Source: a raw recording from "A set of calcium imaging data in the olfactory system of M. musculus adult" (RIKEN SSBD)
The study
In vivo two-photon GCaMP imaging of the adult mouse olfactory system (sensory neurons, their axon terminals in glomeruli, and mitral/tufted cells), comparing activity during nasal airflow and during odors at several dilutions.

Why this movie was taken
It is one recording of the collection, apparently one of several amyl acetate trials. A living, tracheotomized mouse expresses the calcium sensor GCaMP3 in mitral/tufted cells; the signal is inferred to come from their dendrites in glomeruli. Odor: amyl acetate 1:100 (dilution inferred from the file name). Artificial sniffing, one cycle per 0.6 s (inferred). Both panels show the same 509 x 509 µm field, 1.99 µm per pixel. Left: fluorescence in gray, fixed contrast. Right: dF/F against the mean of 48-53 s, 4 µm blur: black no change, red +30%, yellow +80%, white +150% or more, blue -25%, cyan -50%. The 88 frames, 0.429 s apart (3-frame running mean), cover 39.9-77.3 s of an 81 s recording. Stimulus times are not recorded; onset near 55 s is inferred from other sampled trials of this series. No motion or bleaching correction; single sniffs are not resolved, and fast flicker or banding may be aliasing.

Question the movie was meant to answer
Does mitral/tufted calcium signal change around odor presentation and, if so, where, when and in which direction?

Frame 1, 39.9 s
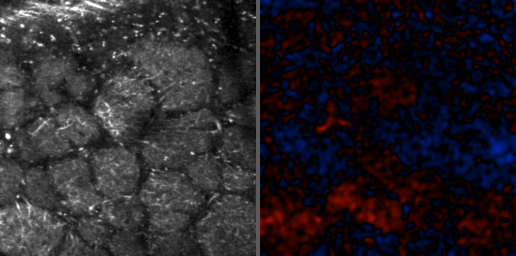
The mouse's olfactory bulb is in its pre-odor state, with mitral and tufted cells driven only by artificial sniffing of, presumably, clean air. Each rounded territory, mostly about 70-130 µm across, is a glomerulus. There, axons of sensory neurons that, from other work, share one odorant receptor release glutamate onto the apical dendritic tufts of mitral/tufted cells, while local interneurons amplify or suppress that drive. GCaMP3 is in the mitral/tufted cells, so the tufts fill the glomeruli with fine neuropil and a few thicker branches, while the dark seams between them probably hold unlabelled periglomerular cells, glia and vessels.

Amyl acetate should recruit only glomeruli whose receptors bind it, and inhibition could lower calcium in others, so the test is which tufts rise, which fall, and when.

At present no glomerulus stands out strongly. Calcium is modestly above the later reference in several glomeruli and slightly below it in others. These weak differences partly form broad bands that cross glomerular borders, so sniff-locked activity aliased by the scan is a likely contributor. One exception is a forked dendrite in a left-central glomerulus, whose signal is raised along its branches, suggesting activity in a single cell, although slight tissue movement could mimic this.

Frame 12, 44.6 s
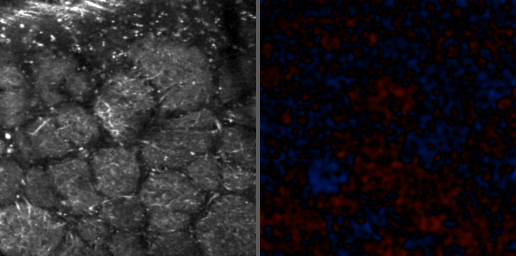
The mitral/tufted network is still in its pre-odor state, fluctuating weakly without settling on any set of glomeruli. The forked dendrite, in the right member of the left-central pair, loses about half of its extra calcium within 1.3 s (from about 14% to 7%), keeps a fluctuating remainder until roughly 43.8 s and is back at reference by 44.6 s. The straight dendrite in the left member stays within a few percent at first and brightens briefly by under 10% near 42 s. Tissue drift is under half a micrometre, so this favours activity in individual cells, followed by calcium clearance and GCaMP3 decay, over movement.

The broad bands also weaken and change place from moment to moment, as expected if sniff-driven activity is being sampled unevenly. The largest swing is in a small glomerulus near the lower edge, right of centre, which rises by about 10% at 43.3 s. By 43.8-44.6 s a glomerulus beneath the left-central pair is dimmer than its later reference across much of its tuft, by only about 3-5%. Because the dip respects the glomerulus's borders, its sister cells probably share less sensory drive or more local inhibition. It is still within the baseline flicker, so it cannot yet be called an inhibitory response.

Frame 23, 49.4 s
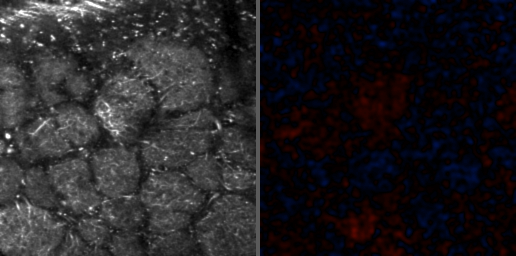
The mitral/tufted network is still idling before the odor, and small calcium fluctuations pass between glomeruli without recruiting a lasting set. The glomerulus beneath the left-central pair returns close to reference by about 46 s, so its dip was a passing lull rather than the start of sustained inhibition. At 48.5 s similarly weak dips of about 3-5% cover that glomerulus and its neighbour toward the centre, and are mostly gone by 49.4 s. The small glomerulus near the lower edge, right of centre, swings furthest, from about 6% above reference at 46.3 s to 7% below at 48.5 s.

Now the brightly branched central glomerulus is slightly raised across its tuft, by about 3%, as is a small one near the lower edge, by about 6%. Signals that follow glomerular borders suit shared input to sister cells, probably sniff-driven sensory drive shaped by local inhibition. Uneven sampling of the sniff cycle could also make glomeruli with different sniff phases rise and fall in turn.

The overall quieting should not be read as falling activity, because from 48 s the frames contribute to their own reference. The tufts keep their resting fluorescence, with no odor-like response yet.

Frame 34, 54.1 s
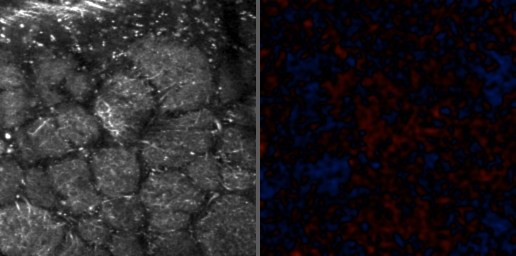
The mitral/tufted network is still idling before the odor, with weak calcium fluctuations passing between glomeruli. The glomerulus beneath the left-central pair fills with a modest rise (about 8%) at 50.2 s, is weaker by 51.1 s, and sits about 3-6% below reference from 52.4 s until now. Because the rise follows the tuft's outline, its sister cells probably shared a brief pulse of sensory or local excitatory drive. Its later dip could be inhibition after the burst, but it resembles this glomerulus's earlier lulls, so it is not evidence of suppression.

The branched central glomerulus flips sign repeatedly by about 3%, lower at 51.9 and 53.2 s and faintly raised at 52.4 and 54.1 s. Such alternation fits sniff-locked activity aliased by the scan: 0.6 s sniffs sampled every 0.43 s would beat at roughly 1.5 s, and the baseline traces do show extra fluctuation at that period. Slower changes in the same traces suggest that spontaneous activity adds to it.

The current frame falls after the reference window, yet no glomerulus stands out. Any odor drive has not visibly reached these cells, and this flicker, within about 12% in every tuft and a few percent in most, sets the level a true response must exceed and outlast.

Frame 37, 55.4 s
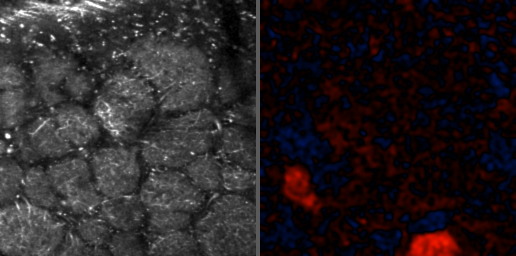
Amyl acetate has probably now reached the epithelium: mitral/tufted cells of two separate glomeruli switch on together, near the inferred onset. Neither stands out at 54.9 s, but by 55.4 s calcium is up by about 23% throughout a glomerulus at the lower edge, right of centre, and by about 13% in a small one toward the left. Frame averaging blurs the exact start and understates the first rise.

Both rises far exceed these tufts' own pre-odor flicker (no more than 5% and 2%) and fill whole tufts while neighbours stay near baseline. This suggests that sensory axons carrying amyl acetate-sensitive receptors are exciting sister cells together, probably with help from local excitation. The left glomerulus's signal tapers past its rounded body along the seam, perhaps through dendrites leaving the tuft. In one of two repeat trials of this odor the same two glomeruli also switch on ahead of the rest, which makes chance activity unlikely; in the other they rise together with several more.

The glomerulus above the lower-edge responder is slightly dim, which could be lateral inhibition, but its dip was already present at 54.9 s and is no deeper than baseline flicker. Whether the two rises outlast a few sniffs remains to be seen.

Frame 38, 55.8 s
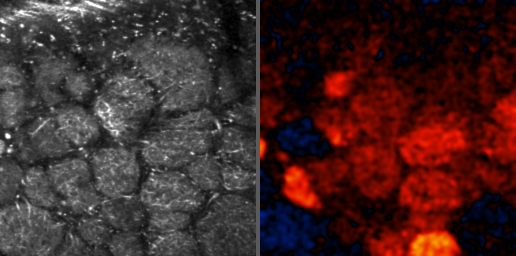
Amyl acetate drive now spreads from two glomeruli to much of the mitral/tufted network, within less than one sniff cycle. The two first responders climb further, to about 45% at the lower edge and 30% at the left. New rises of about 20-25% fill two stacked glomeruli right of centre, one at the right edge and a small one in the upper left (about 27%). Such breadth suits a fairly concentrated odor binding many receptor types. The later glomeruli may have lower-affinity receptors that reach threshold later, though frame averaging blurs the order. A weaker rise of 10-15% across the centre may be mild drive or out-of-focus light.

The left-central pair splits: the right member, which holds the forked dendrite, is excited, most strongly at its lower margin (about 33%), while the left member, with the straight dendrite, sits about 4% below reference. The large lower-left glomerulus is also about 5% down, a little beyond its own pre-odor range. Odor-recruited interneurons could be inhibiting these tufts, but the left member's dip still resembles its earlier lulls. The glomerulus above the lower-edge responder turns from dim to raised, which argues against sustained lateral inhibition there.

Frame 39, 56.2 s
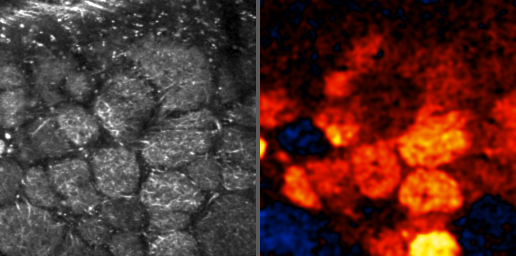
Amyl acetate excitation is now strengthening selectively, sharpening the contrast between recruited and unrecruited glomeruli. The two stacked glomeruli right of centre climb from roughly 20-25% to 45-50%, and the lower-edge responder doubles to about 90%. The left first responder gains less (to about 40%) and the small upper-left glomerulus barely changes, so their drive may already be balanced by inhibition or receptor adaptation.

The round glomerulus below the branched central one doubles to about 32%, while the branched one falls back from 12% to 7%. Out-of-focus light from these brightening neighbours should have raised both, so the lower tuft is probably truly excited. A hot spot of about 70% at the lower margin of the forked dendrite's glomerulus, where the whole tuft averages nearer 40%, suggests that a few dendrites are driven harder than the rest.

The left member of that pair and the large lower-left glomerulus stay about 4% and 7% below reference, while the large lower-right one remains within its flicker. Lateral inhibition through interneurons is plausible for the large lower-left tuft, but overlapping frame averages make this short persistence weak evidence.

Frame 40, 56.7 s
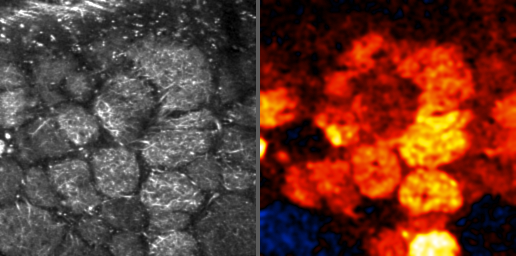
Amyl acetate drive now recruits a late glomerulus while one of the first responders retreats. The large glomerulus at upper right climbs from about 16% to 40% across its tuft, over a second after the first responses, so its sensory axons may carry lower-affinity receptors or need more than one sniff to build effective drive. The strip-like tuft beneath it doubles to about 67%, level with its lower neighbour, and the lower-edge responder reaches about 116%. A left-edge glomerulus also doubles, to about 50%. The branched central glomerulus stays near 15% beside these tufts, so scattered light explains little of their rise.

The left first responder falls from about 40% to 30% while others still climb. Local inhibition or sensory adaptation could cause this, though uneven sampling of sniffs remains possible. The left member of the left-central pair returns to reference, which argues against sustained inhibition there. The large lower-left glomerulus remains about 6% down and is the better candidate for suppression.

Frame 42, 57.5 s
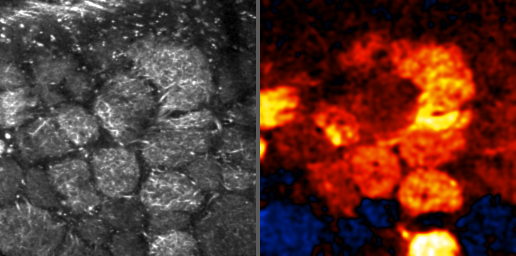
Mitral/tufted cells now split by glomerulus into lasting and short-lived amyl acetate responses. The lower-edge responder peaks near 130% at 57.1 s and stays around 120%, the left-edge glomerulus climbs to about 74%, the strip-like tuft to 85% and the large upper-right one to about 54%. The left first responder meanwhile falls to near reference, as do the small upper-left glomerulus and the tuft above the lower-edge responder. The strip's lower neighbour drops from about 67% to 36% in 0.9 s. That is quick enough for excitation to have largely stopped and left GCaMP3 to decay, through adaptation of sensory neurons or interneuron inhibition. Neighbours with opposite courses rule out a simple fall in odor supply, and the same split recurs in two repeat trials, so chance sampling of sniffs cannot explain it.

Below these, calcium sinks by about 5-8% in the large lower-left glomerulus and by about 5% in small glomeruli between it and the lower-edge responder; the large lower-right one is about 4% down, barely outside its flicker. The left member of the left-central pair has instead turned to excitation, up about 13%. Suppression is therefore shallow and selective, and most convincing in the large lower-left tuft.

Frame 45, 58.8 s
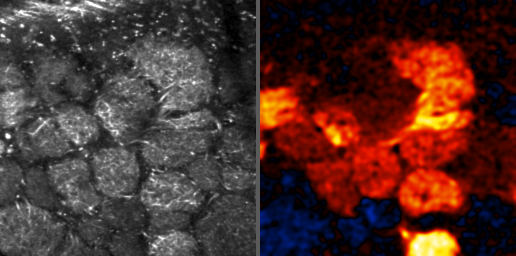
Mitral/tufted excitation is easing to a lower but sustained level. The lower-edge responder declines to about 104%, the left-edge glomerulus from about 74% to 55%, the upper-right one to about 44% and the strip-like tuft from 85% to 70%. These losses of roughly 15-25% over 1.3 s are gradual beside the earlier collapse of the left first responder, so sensory drive probably continues, weakened by receptor adaptation or presynaptic inhibition of the axon terminals. Because these four tufts weaken by similar fractions, a shared cause, including less odor, is possible for them. It cannot be the whole story, since the left member of the left-central pair holds its milder excitation near 15%.

From the strip-like tuft, a thin process follows the seam beneath the branched central glomerulus and keeps calcium well above the tissue on either side. It is probably one or more active dendrites leaving the tuft.

The large lower-left glomerulus and a small one between it and the lower-edge responder stay about 6% below reference, while the large lower-right one is back within its flicker. Inhibition driven by the excited cells could hold the first two down.

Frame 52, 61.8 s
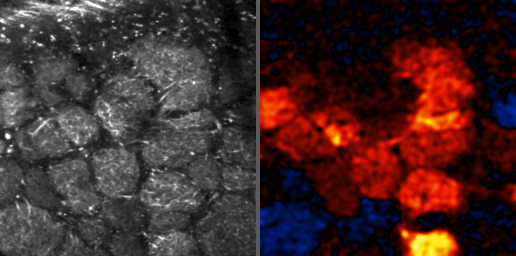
Amyl acetate excitation keeps adapting slowly without ending. The lower-edge responder eases from about 104% to 78%, the left-edge glomerulus to 36%, the upper-right one to 27% and the strip-like tuft to about 46%, over several sniffs. GCaMP3 clearance alone should be faster, as the left first responder's collapse within about a second showed, so sensory drive probably persists at reduced strength. The strip-like tuft and the hot spot in the forked dendrite's glomerulus (still above 60%) keep the highest calcium among their neighbours, so some dendrites remain more strongly driven than the tufts around them.

The large lower-left glomerulus stays 6-8% below reference in every frame, below anything it showed before the odor. Sustained interneuron inhibition or reduced sensory input is now likely there; general bleaching fits poorly, because the branched central glomerulus stays near reference. The left first responder also settles about 3% below reference, small but outside its very quiet baseline. A patch at the right edge, excited until about 58 s, falls to about 10% below reference from 60.5 s, which could be inhibition following its own brief response.

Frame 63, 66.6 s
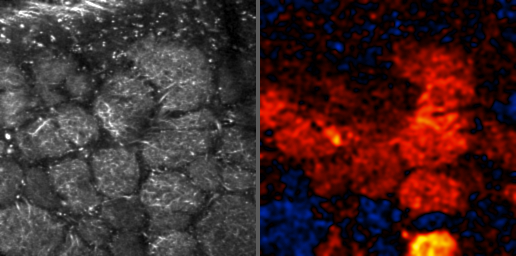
Amyl acetate drive is being redistributed among the responding mitral/tufted cells rather than simply fading. The strip-like tuft drops from about 46% to 32%, while its lower neighbour, which collapsed early, regains calcium from about 19% to 28% by 64-65 s and holds roughly 24-29%. The left member of the left-central pair also gains, from about 16% to 22%, and a small glomerulus near the lower edge, left of centre, creeps up to about 12%. A bleaching trend or a uniform fall in odor supply would not raise some tufts as others decline. Partial release from interneuron inhibition could explain the gains, though recovering sensory input remains possible.

The thin process beneath the branched central glomerulus fades along with the strip-like tuft, supporting its identity as a dendrite of those cells. The hot spot in the forked dendrite's glomerulus holds above 60% until about 65 s, then weakens to about 50%. The lower-edge responder eases to about 60%, so excitation there now adapts very slowly.

The large lower-left glomerulus and a small one between it and the lower-edge responder stay dim in every frame, by about 4-8%, strengthening the case for sustained, shallow suppression.

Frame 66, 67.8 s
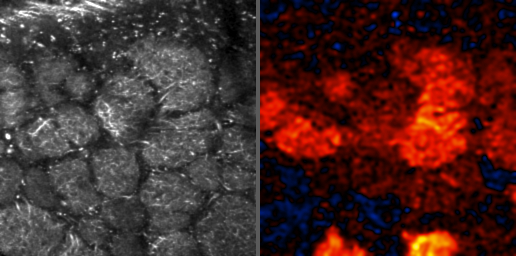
Amyl acetate drive changes sharply, with some mitral/tufted cells losing excitation as others gain it within about a second. The round glomerulus below the strip's lower neighbour drops from about 25% to 10% between 67.0 and 67.8 s. The hot spot in the forked dendrite's glomerulus stays near 57% to 67.4 s, then falls to 37%, and the rest of that tuft fades with it. Meanwhile a small glomerulus near the lower edge, left of centre, climbs from about 10% to 39%, the left member of the left-central pair from 18% to 28%, and the strip-like tuft from 28% to 38%. A right-edge glomerulus, a few percent below reference until now, flashes to about 30% at 67.4 s.

The small upper-left glomerulus, an early transient responder, rises again to about 23%. The dips in the large lower-left glomerulus and above the lower-edge responder shrink to within flicker. Odor offset could produce this, ending drive to some tufts and releasing inhibited ones to rebound; in other mouse work, some juxtaglomerular neurons fire at the offset of isoamyl acetate (PMC3578271). Two repeat trials switch within half a second of the same time, so the change is tied to the stimulus protocol rather than to chance. However, the lower-edge responder remains near 50%, so lingering odor or a changed odor level is also possible.

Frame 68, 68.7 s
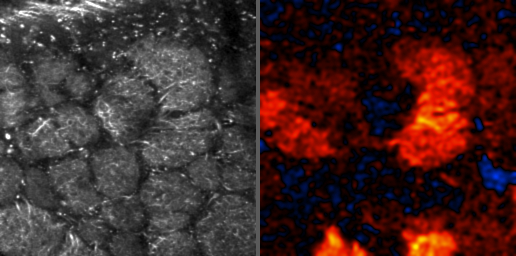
Amyl acetate-related activity finishes a rapid regrouping rather than collapsing. The forked dendrite's glomerulus and its hot spot fall to below 10%, and the two round glomeruli nearby reach reference, so drive to these cells has largely stopped. The small glomerulus near the lower edge, left of centre, peaks near 53% at 68.3 s and is already easing at about 46%, while the left member of the left-central pair peaks near 30% and drops to 20%. These brief pulses fit rebound or off-responses in cells escaping inhibition. The tuft above the lower-edge responder also rises, to about 16%, and the small upper-left glomerulus loses half of its second rise.

The strip-like tuft edges up to about 42% and its lower neighbour holds near 27%; their persistence probably requires continuing synaptic drive, since GCaMP3 decay alone should have lowered them. Odor offset therefore explains the tufts that stopped better than those that persist, unless odor lingers on their receptors.

The large lower-left glomerulus is back at reference, so its long suppression has lifted, probably as local inhibition relaxes. A different patch low on the right edge, raised early in the response, now falls to about 13% below reference, deeper than its pre-odor flicker. Dimming in part of the branched central glomerulus stays within flicker.

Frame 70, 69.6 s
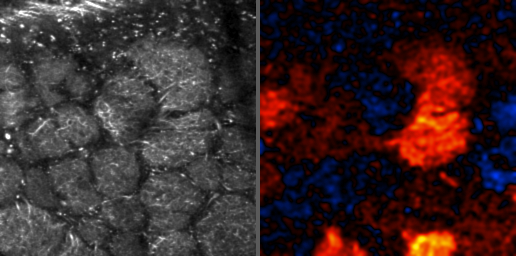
Short-lived activity is shutting off while the core amyl acetate responders stay excited. The left member of the left-central pair, which had been mildly excited for many seconds before its pulse, falls from 20% to about 6%, and the small upper-left glomerulus returns to reference. The small glomerulus near the lower edge, left of centre, eases to about 33%, and the upper-right one to about 21%. Such pulses, lasting one to two seconds, suit a rebound after a change in odor drive and recur in repeat trials, so an aliased sniff response is unlikely.

The strip-like tuft slips slightly to about 37%, its lower neighbour gains to about 32% and the lower-edge responder holds near 50%. Their continued calcium, more than two GCaMP3-scale decays after the 67.8 s shift, points to ongoing sensory drive or lingering odor.

Two patches at the right edge lie about 10-13% below reference, deeper than before the odor, so inhibition or lost input is likely there. The weaker dimming of about 4% across the branched central glomerulus and the row beneath the left-central pair remains within pre-odor flicker. The large lower-right glomerulus is now about 9% above reference, beyond its baseline range, a small late gain.

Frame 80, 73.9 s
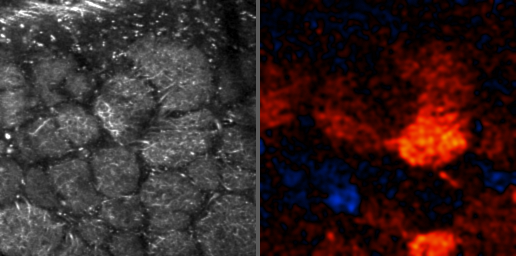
Amyl acetate-related excitation is waning at different rates across the mitral/tufted network. The small glomerulus near the lower edge, left of centre, falls steadily from about 33% to 10%, so its late burst is ending. The upper-right and left-edge glomeruli ease to roughly 13-15%, and the lower-edge responder from about 50% to 34%. These declines last several seconds, slower than GCaMP3 decay alone, so synaptic drive is probably tapering.

The strip-like tuft sinks to about 27%, while its lower neighbour climbs from about 32% to a peak near 42% at 72.6 s and is now the stronger at about 39%. Its cells are gaining drive or being released from inhibition, since slow decay or poor adaptation alone would not raise calcium; lingering odor could sustain it.

Dimming clears from the branched central glomerulus and the upper right edge and shrinks lower on that edge. It instead deepens to about 10-12% in the lower part of one glomerulus beneath the left-central pair, most clearly from 72.6 s onward. The same focal dip appears in two repeat trials, which suggests local inhibition or reduced input, and general bleaching would not be so confined.

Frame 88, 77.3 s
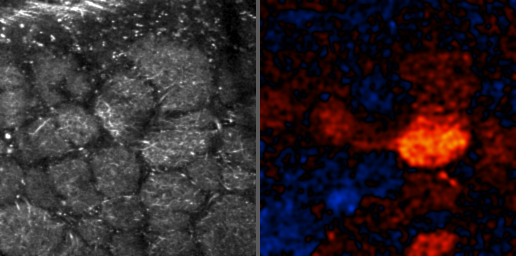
Amyl acetate-related excitation is narrowing to one core glomerulus as the other mitral/tufted responses wane. The lower-edge responder falls from about 34% to 18%, the upper-right and left-edge tufts to about 7-8%, and the strip-like tuft to about 18%. The strip's lower neighbour instead dips to about 31%, then recovers to about 43% by 77.3 s. That needs continuing synaptic drive, from lingering odor, poorly adapting receptors or released inhibition.

The process beneath the branched central glomerulus fades gradually with the strip and does not recover with the neighbour, although it abuts the neighbour's tip. It more likely belongs to the strip's cells, unless several fibres run together there. The forked dendrite's glomerulus keeps a weak excitation of about 10-13%, above its pre-odor flicker.

The large lower-left glomerulus dips about 6% only in the last frame, which is averaged less and flickers more, so this is not evidence of renewed inhibition. The focal dip beneath the left-central pair persists at about 9-13%, supporting local suppression. Calcium therefore changes in both directions, glomerulus by glomerulus, with no second clear shift in drive.

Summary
In each glomerulus, olfactory axons excite mitral/tufted dendrites while interneurons shape that drive. GCaMP3 reports the resulting calcium. From 39.9 to 54.1 s the tufts only flickered, by a few percent in most and never more than about 12%, partly from unresolved sniffs. At 55.4 s two separate glomeruli switched on, and excitation reached many more within about 2 s. By 57.5 s the lower-edge responder stood near 120%, while the left first responder had already returned near reference and the large lower-left tuft had dimmed by about 8%. Most surviving responses then declined over many seconds, slower than GCaMP3 decay alone, so synaptic drive probably continued. Between about 67 and 68.7 s activity regrouped: the forked dendrite's glomerulus and the round tufts lost their calcium as others pulsed, and the long dip of the large lower-left tuft lifted. By 77.3 s the tuft below the strip dominated at about 43%, with weaker excitation elsewhere.

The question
Yes, calcium changes near the inferred onset, in both directions and glomerulus by glomerulus. Excitation begins by 55.4 s, is broad and strong at 57.5 s, and far exceeds the flicker seen at 39.9 s. It follows glomerular borders, with different time courses in neighbouring tufts. Decreases are much shallower, about 5-13%. The most convincing are in the large lower-left glomerulus (about 6%, 56-66 s) and in a focal patch beneath the left-central pair (about 10%, 72.6-77.3 s). Two repeat trials of the same odor in the same field show the same map, both of these decreases, and the same onset and regrouping within about half a second. The pattern is therefore locked to the stimulus protocol and is not chance flicker, aliasing or bleaching. The regrouping, about 12 s after onset, is probably odor offset, with lasting excitation afterward in some tufts. Without stimulus times or a clean-air trial, odor causation, true latency and offset cannot be proven, and dimming could be inhibition or reduced input.

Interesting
1. The strip's lower neighbour collapsed early, partly recovered by 64-65 s, and ended strongest. This could reflect release from inhibition, or odor lingering on its receptors. The time course is clear; the cause is uncertain. Test: log odor with a photoionization detector, image axon terminals and mitral/tufted cells together, and block GABA receptors locally.

2. Near 67.8 s, a small lower-edge glomerulus, the left member of the left-central pair and a right-edge glomerulus pulsed as the forked dendrite's glomerulus and the round tufts fell. This is probably an off-response or rebound; neurons around glomeruli are known to respond at the offset of isoamyl acetate (PMC3578271). Sure of the switch, which repeats across trials; moderately sure of its meaning. Test: vary odor duration, and see whether the switch moves with it, using sniff-locked faster imaging.

3. A thin process beneath the branched central glomerulus stayed active and followed the strip-like tuft's time course rather than that of the neighbour whose tip it touches. It could be a dendrite of the strip's cells or several fibres passing together. Low confidence. Test: sparse labelling, z-stack tracing and single-cell imaging.

